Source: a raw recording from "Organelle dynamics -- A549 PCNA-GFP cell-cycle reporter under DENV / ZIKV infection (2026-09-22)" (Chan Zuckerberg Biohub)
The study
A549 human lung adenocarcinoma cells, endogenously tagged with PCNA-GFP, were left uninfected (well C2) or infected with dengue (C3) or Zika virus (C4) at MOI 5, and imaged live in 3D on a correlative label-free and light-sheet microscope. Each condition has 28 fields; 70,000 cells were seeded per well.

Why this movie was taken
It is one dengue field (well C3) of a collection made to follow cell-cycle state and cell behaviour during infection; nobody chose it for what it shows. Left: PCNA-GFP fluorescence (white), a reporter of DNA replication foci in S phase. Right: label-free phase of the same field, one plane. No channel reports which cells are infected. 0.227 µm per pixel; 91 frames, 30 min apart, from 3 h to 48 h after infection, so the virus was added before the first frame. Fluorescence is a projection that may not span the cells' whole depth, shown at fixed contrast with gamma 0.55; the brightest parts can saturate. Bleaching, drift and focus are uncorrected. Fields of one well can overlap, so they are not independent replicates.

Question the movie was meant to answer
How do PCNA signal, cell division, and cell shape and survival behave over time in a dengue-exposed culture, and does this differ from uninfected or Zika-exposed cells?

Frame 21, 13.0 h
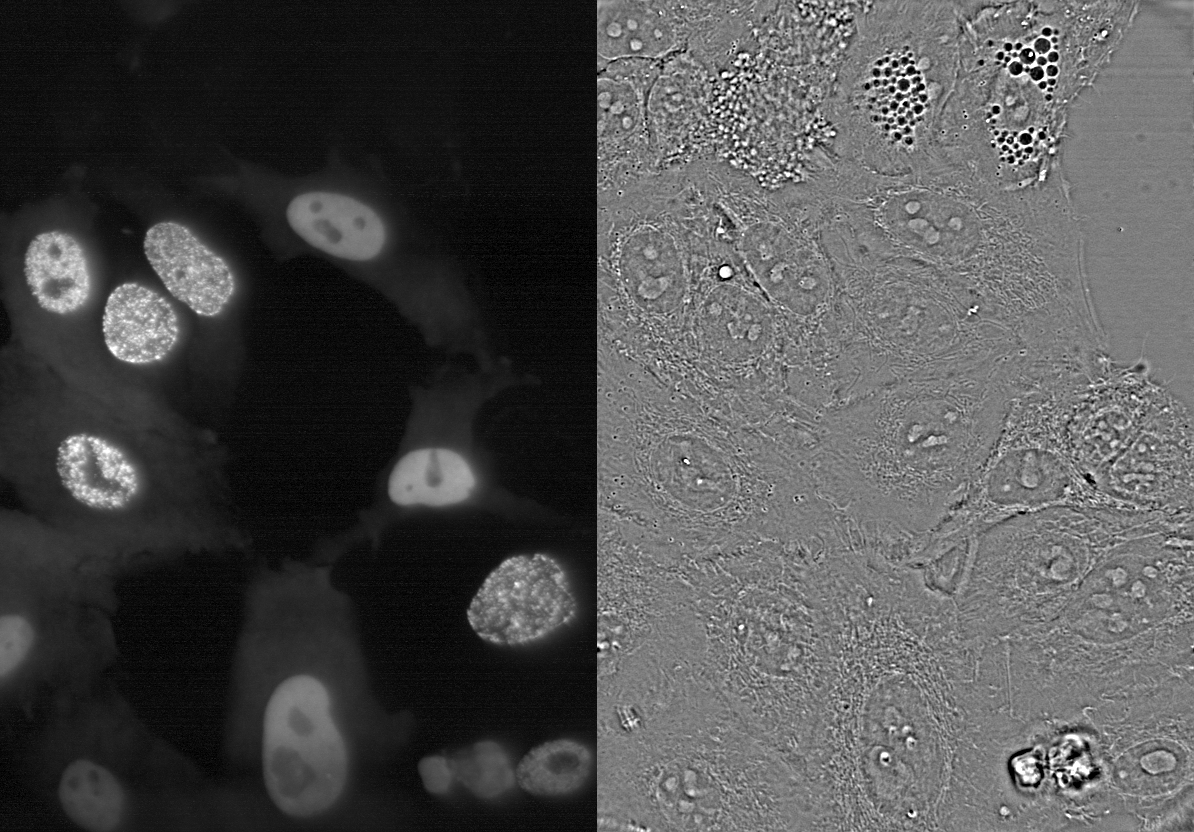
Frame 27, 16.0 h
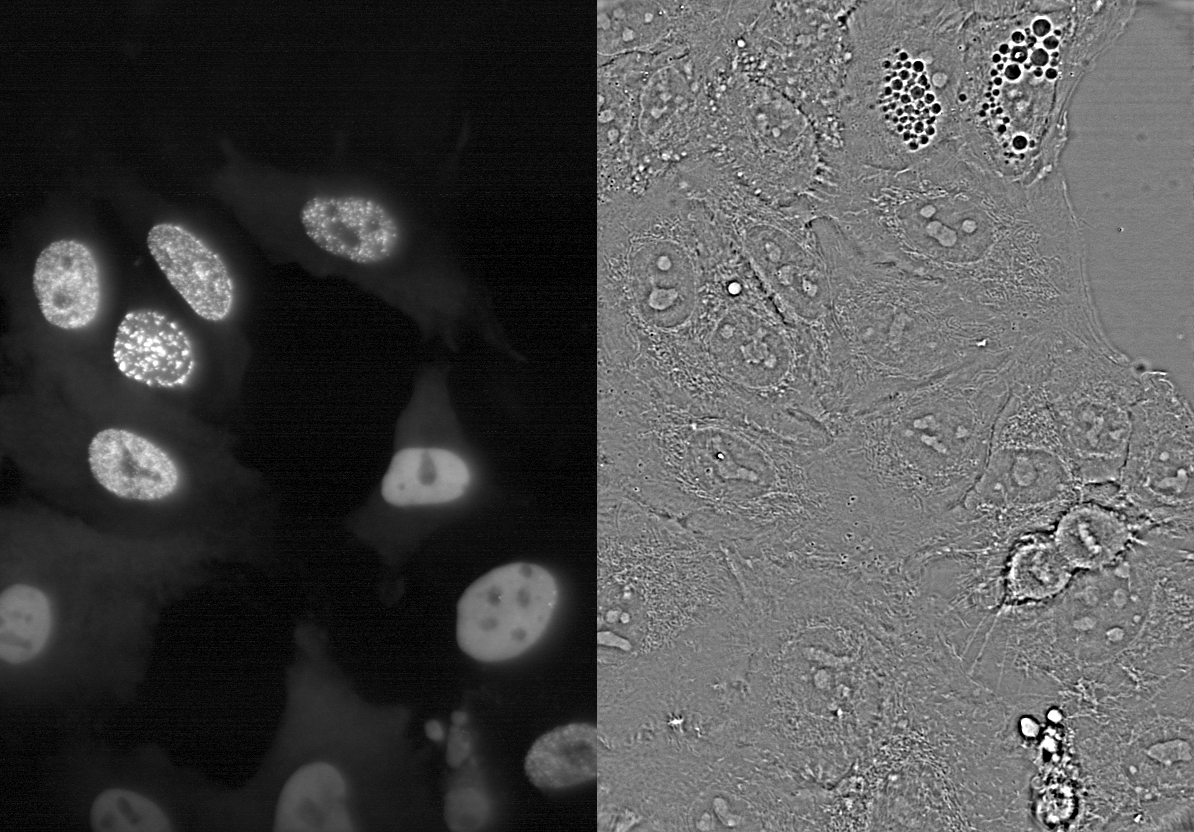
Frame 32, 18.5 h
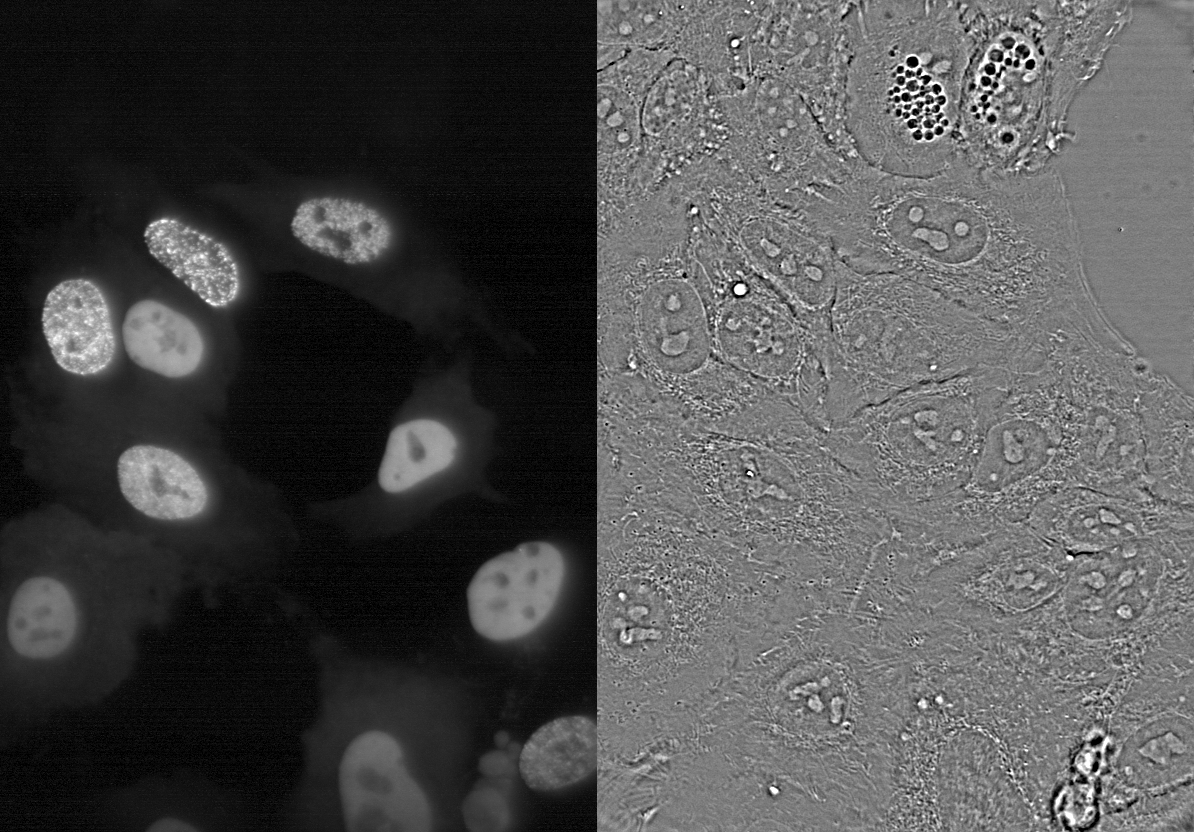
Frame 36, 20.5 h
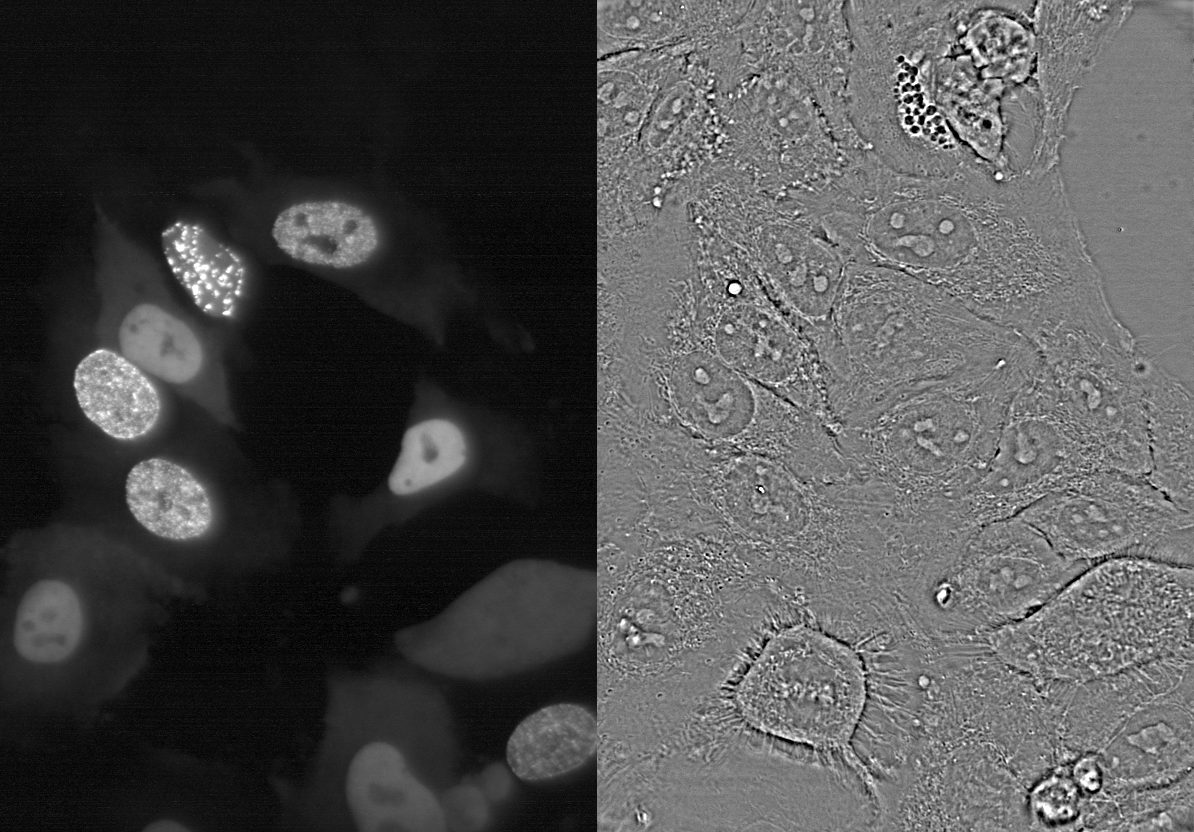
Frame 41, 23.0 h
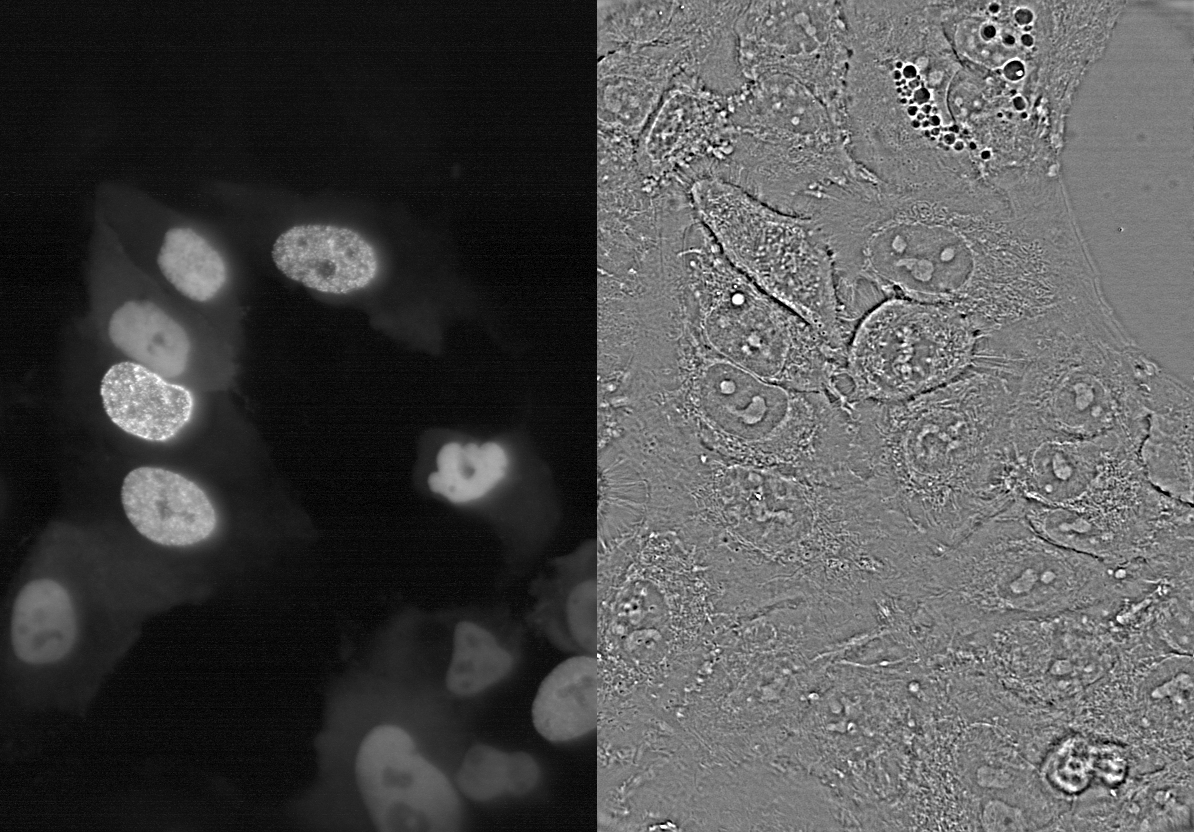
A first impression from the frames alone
One living cell holds fine PCNA foci for over 35 h and never reaches the coarse late-S pattern. Seen: foci appear by 12.5 h, become faint at about 18–19 h and 25–29 h, sharpen at 30–31 h, persist finely to 44 h and are sharper at 46.5 h, with no mitosis in between. The cell stays flat and does not vacuolate markedly. Uninfected cells followed in this experiment needed about 12–17 h. Inference: it could be a stalled or very slow S phase, PCNA retained on DNA after synthesis through failed unloading, repair synthesis, or a second S phase without mitosis. The long survival is notable because its neighbours with cycle failure died.

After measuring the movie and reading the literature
One dengue-exposed cell never finished copying its DNA
One cell in a dengue-exposed culture switched on its DNA-copying spots at 12.5 hours and still showed weak, flickering spots at 48 hours without the normal end-stage pattern; five other cells of that well, out of thirteen followed, also lost their spots without it, against none of nine uninfected cells.

First, what could not be tested: whether the cell was infected, whether DNA was being made, and how much DNA it held. What follows is PCNA pattern only.

A normal S phase goes from early foci that spare nucleoli, through fine and rim-associated foci, to coarse spots, then to none. Nine of nine uninfected S phases followed to their end did so; the seven with start and end in view took 12.5-17 h.

The dengue-exposed nucleus began normally, within one frame at 12.5 h. From 17.5 h its foci faded, re-flared near 20 h, fell to faint speckle at 24-30 h, fluctuated, and sharpened at 45-48 h, with no coarse stage, division, death or marked vacuolation. The speckle is weak, but 71 of 72 frames exceed the 99th percentile of brightness-matched nuclei without foci. The reader's description holds, with two corrections: it missed the flare near 20 h, and in the troughs most PCNA is diffuse.

Related endings occur in the same well. Two more nuclei in this field, two adjacent ones in C3_0020 and one in C3_0094 lost their foci without coarse spots. With the focal cell that is 6 of 13 followed S phases, or 6 of the 9 that began during filming; four already under way at 3 h finished normally. Controls: 0 of 9. The count is post hoc, with one well per condition and cells that are not independent. Only the focal cell shows the long, fluctuating course.

A neighbour gives the most useful comparison. Its foci vanished for two frames, returned within an hour, and it reached late S after 25 h. Hydroxyurea-stalled forks lose and regain PCNA in this way.

My inference is an unfinished, largely stalled S phase with intermittent PCNA reloading. Evidence against it: four of the other five cells' losses came after about 10-13 h, close to a normal S length, with nuclear growth, so some may have completed replication with an altered last stage; and two control endings had contrast (0.166, 0.186) near the dengue cases (0.147, 0.153). Repair speckle after early exit stays possible. Failed unloading is less likely because bright lasting foci are not seen; a second S phase lacks a focus-free gap, though the final rise is open. Missing depth in the projection is an unlikely but unexcluded contributor.

S-phase arrest by infection is a known kind of effect (abstracts). I found no account of live replication foci in dengue, and there is no source paper. Blind scoring of all 28 fields per well, then EdU, DNA content and viral antigen in the same cells, would decide.

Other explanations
1. Very slow continuous S phase, about 15%: fits lasting foci; against, contrast far below control S phases for most of 24-45 h.
2. Early S exit followed by repair-type PCNA speckle, about 14%: fits C3_0020 track 2/25 and main track 17 well (residual 0.036-0.044 after foci go in 1-3 frames); fits the focal cell less well because foci return to 0.10.
3. Failed PCNA unloading, about 4%: predicts bright lasting foci; most PCNA here is diffuse.
4. Second S phase without mitosis, about 5%: no focus-free gap at 30 min sampling and no early-S pattern, but the 45-48 h rise could be its start.
5. Artefact, about 2%: see projection check. Same-movie and matched nuclei without foci stay at 0.02-0.04.
Causes other than virus: well-to-well differences and signals or debris from dying neighbours are not excluded; light damage is less likely because controls under the same schedule finish S.

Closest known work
Nearest opened: PMC11765805 (passages): hydroxyurea dissolves PCNA foci within about 5 min, a residue stays, foci return on washout. Same: loss, residue and reloading in one live nucleus. Differs: drug, HeLa/PC3/DU145, about an hour, no virus. What is left as new: such a course without a drug, lasting over a day, in a dengue-exposed culture.
PMC9093132 (opened, passages): Zika in neural progenitors gives DNA damage without Chk1/Chk2 activation and mitotic catastrophe. Differs: Zika, mitotic end point; the focal cell never enters mitosis.
Abstract only: PMC9469085 (Neospora S-phase arrest, PCNA sub-phases, fixed cells); PMC9235186 (duck hepatitis A virus raises S fraction by flow cytometry), so S-phase arrest by infection is a known kind; PMC6914801 (ATAD5 unloads PCNA at stalled forks); PMC3447815 (normal live PCNA patterns); PMC5004807 (dengue NS5 in the nucleus affects splicing).

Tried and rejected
Whole-nucleus high-pass SD rejected because nucleoli set its baseline. A check gave no output; rerun as a check. Automatic S durations miss starts near mitosis and split the focal episode; endings checked by eye in 16 selected nuclei. A micronucleated control that looked stalled (C2_0045) finished in about 18 h with bright foci and rounded for mitosis; its measured end peak is only 0.186. Integrated PCNA was not used as DNA content. Short, dying or edge-cut dengue tracks (for example C3_0020 tracks 21 and 27, C3_0094 track 28) were not scored. Zika could not be scored. Searches on dengue and replication foci found nothing direct; they cover open titles and abstracts only.
Projection check: the projection may omit depth, and the z-stack was not available, so foci outside it in the troughs, or late-S spots outside it, cannot be excluded. It is an unlikely cause of the fading: nucleolar outlines stay sharp in the troughs, and in the neighbour's two-frame loss the nucleus becomes slightly brighter (0.49 to 0.53) while the focal nucleus beside it is unchanged. Saturation is zero from 14.5 h to 16.5 h and from 17.5 h on in the frames printed.

